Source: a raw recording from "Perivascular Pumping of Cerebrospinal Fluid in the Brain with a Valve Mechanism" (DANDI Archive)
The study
The authors image penetrating branches of the middle cerebral artery in living mice by two-photon microscopy, at two depths (0 and 100 µm), and stimulate the whiskers with air puffs to study functional hyperemia, the blood-flow response to neural activity. They ask how arterial wall motion could pump cerebrospinal fluid along the spaces around these vessels.

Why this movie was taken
It is one of many recordings collected to follow arterial diameter with and without stimulation; it was not picked for what it shows and may be uneventful. Male C57BL/6JRj mouse 305, 99 days old, recording 2, 100 µm plane (depth from the session name; the file's stock text says 0 µm). One grayscale panel: FITC in the blood makes vessel lumens bright, so their width reports diameter. The round profile near the centre is the penetrating artery in cross-section; other vessels surround it. Baseline 0 to 30 s, air puffs 30 to 60 s (protocol timing), no stimulus 60 to 97 s. Each of 175 frames averages 33 raw frames (about 0.6 s), so heartbeat pulsation is not resolved. The cerebrospinal fluid is not labelled. Fixed contrast, enlarged 3x, no motion or bleaching correction; scale not recorded.

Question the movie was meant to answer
Does the width of the artery's lumen change across baseline, whisker stimulation and the period afterwards, and if so, when and how?

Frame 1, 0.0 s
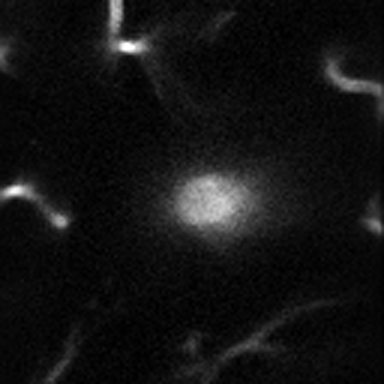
A penetrating branch of the middle cerebral artery carries blood from the cortical surface down into the tissue, feeding the capillaries that supply neurons. FITC marks only the plasma, so the large round profile is its lumen. The smooth muscle ringing it, the astrocyte endfeet and the perivascular space with its cerebrospinal fluid are unlabelled and lie somewhere in the dark surround. The thin curved segments around it are probably mostly capillaries running through the plane, and the gap between them and the artery fits the capillary-poor sleeve known around cortical arterioles.

Smooth muscle normally holds such an artery partly constricted. In other work, active neurons and their neighbours release signals that relax it within a second or two, widening the lumen, while slow spontaneous vasomotion changes its width even at rest. The whisker puffs will test whether this artery dilates; a moving wall could displace the fluid around it.

Now, before any puff, the artery is open and filled with labelled blood. Its lumen is slightly oval, with a soft flank on one side, perhaps because the vessel runs obliquely through the optical section, so its true wall is less certain there. One frame gives a starting width but cannot reveal tone or vasomotion.

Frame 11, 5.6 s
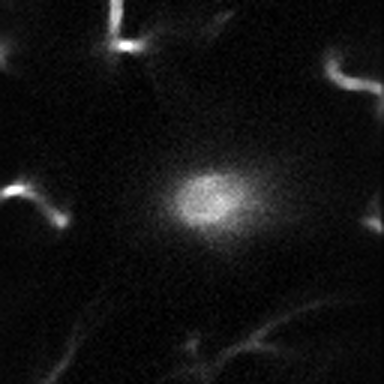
The artery holds roughly the same calibre through these first seconds of baseline, so its smooth muscle shows no clear net relaxation or constriction. The sharp side of the lumen stays in place, and its cross-section varies by only about 2%, the size of the flicker between frames. That fits steady resting tone. Vasomotion is not excluded, since in other work a cycle often takes around 10 s, longer than this interval.

The faint vessel running from the bent capillary toward the artery fades and reappears more than once, while the capillaries lying squarely in the plane keep their shape and width. Slight movement in depth, perhaps with breathing, could do this, and so could a changing share of unlabelled blood cells in so thin a vessel; these frames do not separate the two. In an oblique artery movement in depth could alter the soft flank without any wall motion, so the sharper edge is the safer guide to diameter.

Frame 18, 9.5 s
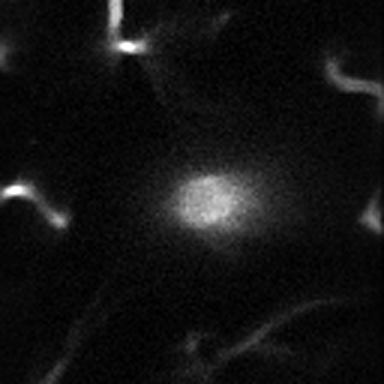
The artery still holds its resting calibre about 10 s into baseline: the sharp side of its lumen has not moved, and the soft flank changes no more than between neighbouring frames. Its smooth muscle is probably keeping steady tone. The record now spans roughly one typical vasomotion cycle, so a large slow oscillation of that period looks unlikely here, though a small or slower one could be hidden by the blurred edge.

The surrounding capillaries do change, but not as a shared vascular response would. The one at the edge beside the artery's soft flank loses its bright lower part for a moment near 8.9 s and regains it, with a longer bright stretch, by 9.5 s. The hooked capillary next to it keeps its place, and the vessels brighten and dim largely independently. A passing run of unlabelled blood cells displacing plasma in that one vessel is at least as likely as a depth shift, which should affect neighbours together.

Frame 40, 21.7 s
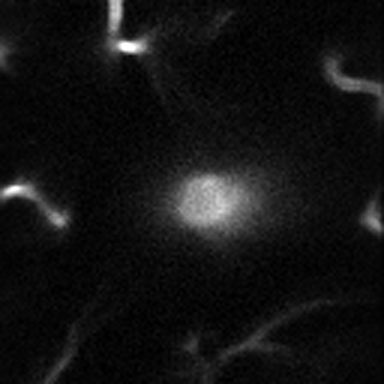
The artery keeps its resting calibre to about 22 s, so its smooth muscle is still neither relaxing nor constricting by an amount visible here. Its cross-section wanders by only 1 to 2% around its mean, and its borders stay in place while the soft flank flickers. This stretch of baseline now spans about two typical vasomotion cycles without a repeated widening and narrowing, which makes a large spontaneous oscillation less likely still. Small wall movements could remain hidden in the blur.

The faint vessel on the opposite side from the artery's soft flank varies in sharpness and visible length, and near 19.5 s briefly shows a brighter spot along its course. The brighter capillaries keep their course and width. Blood cells passing through these thin vessels, or slight movement of tissue through the plane, could both do this. With puffs due at 30 s, this steady lumen gives a useful reference for any dilation.

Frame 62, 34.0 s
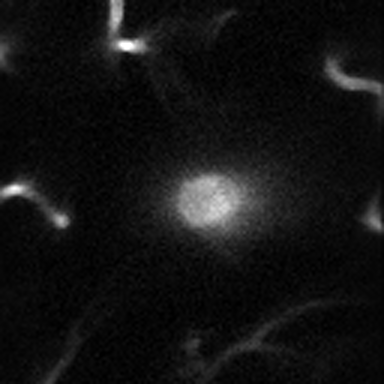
The artery shows no dilation about 4 s after the puffs were due to start, although in other work penetrating arterioles dilate rapidly and peak within the first 5 s of whisker stimulation (PMC9780254). Its cross-section is if anything about 3% smaller from 30 to 33 s, because the soft flank draws in slightly, which makes the lumen look rounder; by 34.0 s it is back at its baseline size. The sharp side and the upper and lower borders move by no more than about the flicker. So small a dip, confined to the blurred flank, does not establish constriction.

The thin vessel on the side away from the soft flank breaks into separate pieces from about 29.5 to 30.7 s and is continuous again by about 32 s. The pieces are brighter than the line they replace and the gap between them is sharply dark, while neighbouring vessels do not change. That fits blood pausing in this one capillary: when flow stops, unlabelled cells and plasma sit as separate blocks instead of blurring into an even line. It starts just before the nominal puff onset, so the puffs need not have caused it. A slower arterial response could still follow.

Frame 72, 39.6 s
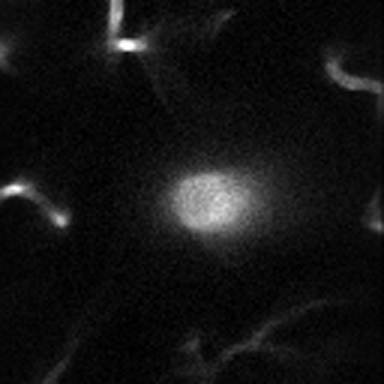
The artery now dilates, in two steps. From about 34.6 s, some 4 to 5 s after the puffs were due to begin, its cross-section rises by about 5%; then from 39.0 s it widens abruptly, reaching about 23% above baseline at 39.6 s, or 11% in diameter. The baseline wandered by less than 2%. The sharp side, the soft flank and the lower border all move outward, the upper border only a little, so neither sideways drift nor spreading of the blurred flank alone explains it. This is what relaxing smooth muscle would produce, probably as functional hyperemia, although the neural signal is not seen and the main rise is late for a first response.

The bright capillaries hold their positions to within a small slow drift and do not broaden with the artery. The arched capillary and the vessel at the edge beside the soft flank dim, the latter in one step near 34.6 s, well before the main arterial rise, so their dimming does not track it. A dilating wall would press on the unlabelled perivascular space, but any fluid movement is invisible here.

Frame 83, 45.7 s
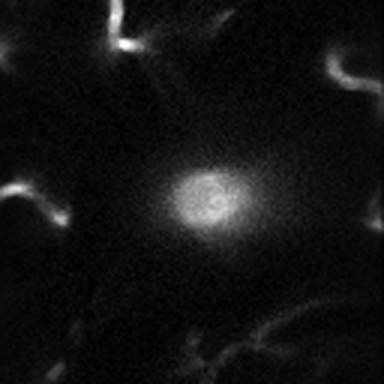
The artery reaches its first peak at about 40.1 to 40.7 s and then narrows while the puffs should still be on. At the peak its cross-section is about 30% above baseline, or 14% in diameter; by 45.7 s it has fallen to about 13% above. The soft flank and the lower border draw in most and the sharp side a little, while the upper border keeps its outward position. Smooth muscle is probably regaining tone after an early, transient relaxation, since in other work dilation to a long stimulus has separate early and late phases (PMC9780254). The artery is still clearly wider than at rest.

The thin vessel away from the soft flank breaks into pieces at 44.6 s and stays so. The pieces again stand out brighter than the earlier line, with a sharply dark gap at a fixed place, and the artery is gradually narrowing throughout. Flow has probably stopped in this capillary, leaving a static block of blood cells between blocks of plasma; a shift in depth would not brighten one part and empty the next.

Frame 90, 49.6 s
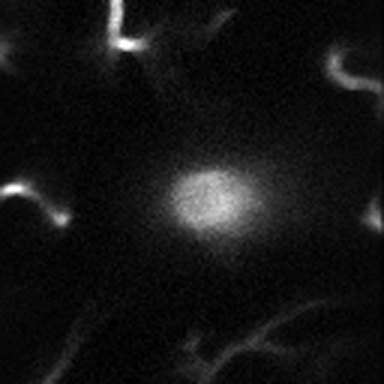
The artery dilates a second time while the puffs should still be running. It first narrows to about 9% above its baseline cross-section at 46.8 s, then widens quickly from about 48.5 s to 27% above at 49.6 s, close to the first peak. The soft flank moves out most in this rise and the upper and lower borders a little, while the sharp side holds an outward position it never gave up after the first dilation. Both axes of the lumen are 11 to 12% longer than at rest, so this is probably smooth muscle relaxing again around an already dilated state, though the blurred flank may exaggerate the speed.

The thin vessel away from the soft flank keeps the same bright pieces and dark gap until 49.1 s and is a continuous line at 49.6 s, after about 5 s of probable stall. Flow resumes within about a second of the artery beginning to widen, and the vessel at the opposite edge brightens in the same moments. Higher inflow could have freed both, but one coincidence cannot show that.

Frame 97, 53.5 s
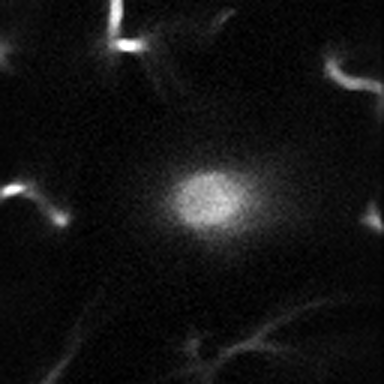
The artery narrows again through 53.5 s, while puffs should still be on, so its second dilation was as brief as the first. Its cross-section falls from about 27% to about 9% above baseline in four seconds. The soft flank withdraws most, but the sharp side and the upper and lower borders also move inward, beyond the flicker on most sides. All-round narrowing is what smooth muscle regaining tone would produce. The lumen has not fully returned to its resting width, so the artery is fluctuating above baseline under a stimulus that should be continuous.

The thin vessel away from the soft flank stays a continuous line, so flow there has probably resumed while the artery narrows. The hooked capillary beyond the soft flank loses its bright upturned end by 53.5 s as its horizontal part brightens, without a change in width. That could be slight tilting of the tissue or a changing share of blood cells; either way it does not resemble the all-round arterial change.

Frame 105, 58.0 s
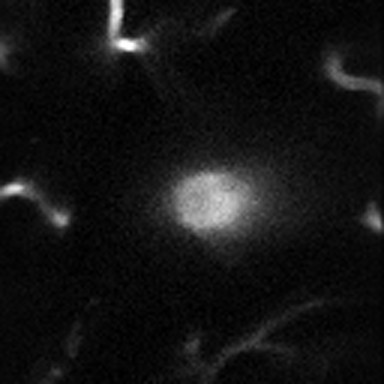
The artery dilates a third time just before the puffs are due to end. It first settles to about 5% above its baseline cross-section at 55.8 s, close to rest, then widens from 56.9 s to about 22% above at 57.4 to 58.0 s, or 10% in diameter. The lower border and the soft flank move out most, the sharp side clearly and the upper border slightly. Smooth muscle is therefore probably relaxing again. The interval of 8 to 10 s between peaks is within the range of slow vasomotion, so an oscillation set off or strengthened by the stimulus is one possible reading.

The thin vessel away from the soft flank breaks up again from 54.6 s, near the artery's narrowest point, and stays in the same pieces through 58.0 s although the artery has widened by then. The dark gap lies at a different place along the vessel than in the previous stall, as expected if a new arrangement of blood cells has come to rest. Arterial widening alone is thus not enough to restart flow in this capillary.

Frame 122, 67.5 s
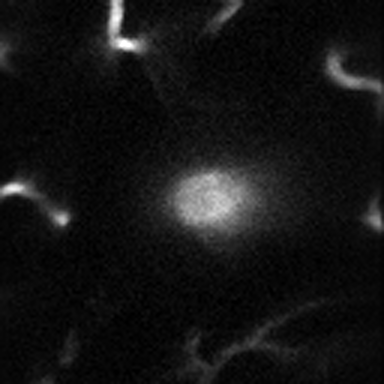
The artery widens to its largest size of the recording just after the puffs are due to stop at 60 s. Its cross-section stays about 18 to 22% above baseline until 61.3 s, then rises to about 34% above at 63.0 s, or 16% in diameter, before falling to about 13% above by 67.5 s. Both axes lengthen by about 15%, and all four borders move out and then draw in. Smooth muscle probably relaxes further and then regains tone. In other work whisker stimulation prompts running at its offset as well as its onset (PMC9780254), and such arousal could add to the dilation; body movement is not recorded here.

Blood flow changes in single capillaries. The thin vessel away from the soft flank is continuous from about 60.2 s, after more than 5 s in pieces, with brief breaks at 62.4 and 67.5 s. Beyond the bent capillary, a bright front enters the short vessel from its far end at about 64.7 s and advances along it until about 67 s, while the old dim content shrinks ahead of it. That is probably plasma replacing a column rich in blood cells, not tissue moving in depth.

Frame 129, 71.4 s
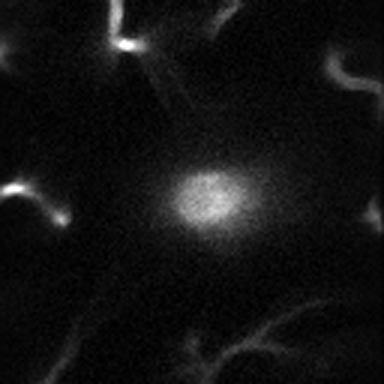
The artery goes on narrowing and is back near its resting size by 71.4 s, about 11 s after the puffs were due to end. Its cross-section falls smoothly from about 13% to about 2% above baseline, with the soft flank, sharp side and both other borders all drawing in by about a unit or more of their earlier outward shift. Smooth muscle is therefore probably regaining its resting tone. The smooth decline contrasts with the quick rises before it, as expected if the vessel relaxes on a signal and recovers gradually when it fades.

The capillaries do not share this course. The short vessel beyond the bent capillary keeps the brightness it gained, so the change in its content is lasting. The hooked capillary dims after about 69 s without narrowing, and the vessel below it also dims. The thin vessel away from the soft flank is in pieces at 67.5 s and a continuous line at 68.0 s, too abrupt for the gradual arterial change, so a momentary pause in its own flow explains it better.

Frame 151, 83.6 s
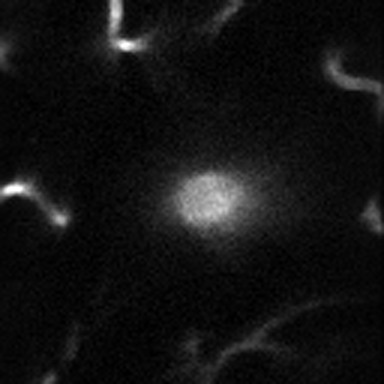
The artery stays at about its resting calibre, now more than 20 s after the puffs were due to end. Its cross-section lies within about 2% of the baseline mean throughout, no more than it wandered before the puffs. Its smooth muscle is therefore probably holding steady tone, with no late dilation, no clear undershoot below resting width and no large vasomotion cycle over these 12 s. The repeated widening seen earlier is absent.

The hooked capillary brightens and dims more than once, with high points near 73.6 and 78.6 s, and keeps its width, so its dimming before 71.4 s was one of a series of reversible fluctuations, probably in how much plasma and how many cells it carries. The thin vessel away from the soft flank breaks for a moment at 76.9 s, then falls into pieces at 82.5 s and is still so at 83.6 s, with brighter plasma on each side of a sharp dark gap. Flow has probably stalled there again, now with no arterial change around it, which separates this stall from changes in arterial tone.

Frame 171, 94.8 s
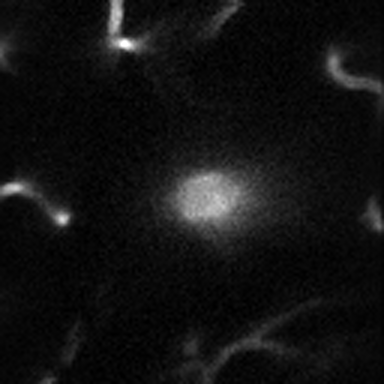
The artery keeps close to its resting calibre, about 35 s after the puffs were due to stop, so its smooth muscle is probably holding steady tone, with no late dilation. Its cross-section drifts to about 3 to 5% below baseline, but almost wholly because the soft flank draws in: the sharp side does not retreat, and the slight upward shift of the borders is matched by the nearby capillaries. A changing slice through an oblique vessel, helped by slow dimming of the core, explains this better than constriction, so an undershoot is not established.

The main event is in the thin vessel away from the soft flank, which stays in pieces through the whole interval. The same dark gap and the same bright blocks keep almost the same place for more than 11 s, creeping only slightly. Blood cells have probably come to rest there with plasma trapped on either side. In other work most capillary stalls in mouse cortex last less than 8 s (PMC10495839), so this one is long. The short vessel beyond the bent capillary remains bright, so neighbouring vessels are not failing together.

The artery's earlier widening, repeated three times from 39 s and largest at 63 s, was therefore transient.

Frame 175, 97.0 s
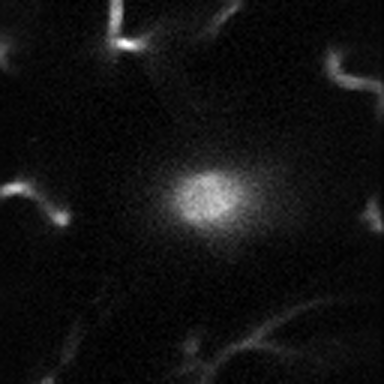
The artery ends the recording close to its resting calibre, so its smooth muscle is probably still holding steady tone about 37 s after the puffs were due to stop. The sharp side and upper border of its lumen hold. Only the soft flank lies slightly inside its baseline position, which in an oblique vessel is weak evidence for constriction.

The thin vessel away from the soft flank is still in pieces at 97.0 s, so its probable stall has lasted at least 14 s and its end is not recorded. The hooked capillary bends more sharply at its upturned end, and the descending piece at its far end, which has been visible on and off since the first frame, is clear again; slight tilting of the tissue could explain both. This last interval adds no evidence for a late arterial response. It does show that a capillary can stay without visible flow while the artery nearby is open at its normal width.

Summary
The penetrating artery carries blood into the cortex. In other work, active neurons cause its smooth muscle to relax, raising local flow, and a moving wall could displace the surrounding cerebrospinal fluid. Only plasma is labelled here, so wall motion is inferred from the lumen, and neural activity and fluid stay unseen. Through the 30 s baseline the artery's cross-section wandered by less than 2% (standard deviation). It rose about 5% from 34.6 s, then jumped to 30% above baseline (14% in diameter) at 40 to 41 s. It fell back to 9%, rose to 27% at 49.6 s, fell to 5% at 55.8 s, rose to 22% at 58 s and peaked at 34% (16% in diameter) at 63.0 s, just after the puffs were due to end. It then narrowed smoothly and was within 2% of baseline by 71.4 s, where it stayed until about 84 s, with only a slight inward drift of the soft flank later. Smooth muscle probably relaxed in three waves and then regained tone. Meanwhile single capillaries probably stalled and restarted on their own.

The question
Yes. The lumen widens during the stimulus period and returns afterwards. The widening is clear, about 14% in diameter at the first peak against a baseline wander below 1%, and appears on both axes, at low, middle and high brightness cut-offs. The capillaries do not broaden or brighten in step with it, and their slow drift is too small to explain it. The best comparison is 34.0 s with 40.7 s, and 63.0 s with 71.4 s. The soft flank makes exact sizes uncertain, and cause rests on one trial. In another mouse (311), recordings at both depths widened early in the puffs and again near 60 s, which supports a link with the stimulus protocol. However, the next 100 µm recording of this same artery showed no widening during the puffs and one brief widening of about 11% near 85 s, so the response was not reliable and spontaneous dilation also occurs.

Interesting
1. The artery dilated in waves 8 to 13 s apart, and the largest came after the puffs were due to end. The last wave began at 56.9 s, before the nominal end, so either puff times are approximate or it is not a simple offset response. Vasomotion recruited by the stimulus, or running and arousal, which other work reports at stimulus onset and offset (PMC9780254), could cause this. Confidence is high for the waves, low for the cause. Repeated trials with recorded puff times, body movement and sham puffs would separate these.

2. The thin vessel away from the soft flank broke into bright pieces with sharp dark gaps from 29.5 to 30.7, 44.6 to 49.1, 54.6 to 59.7 and 82.5 s to the end, with momentary breaks between. Each long episode had its own fixed pattern, which fits flow stopping and starting, and did not track arterial width. Most cortical stalls in other work last under 8 s (PMC10495839); the last here exceeds 14 s. Confidence is moderate to high. Line scans with labelled red cells and leukocytes would show what blocks it.

3. The short vessel beyond the bent capillary filled with brighter plasma from its far end between about 64.7 and 67 s, as the artery narrowed, and stayed bright. Blood may have been rerouted at an upstream branch, or its share of red cells may have dropped. Confidence is moderate for the filling, low for the cause. Volume imaging of red cell flux through the connected branches would test this.

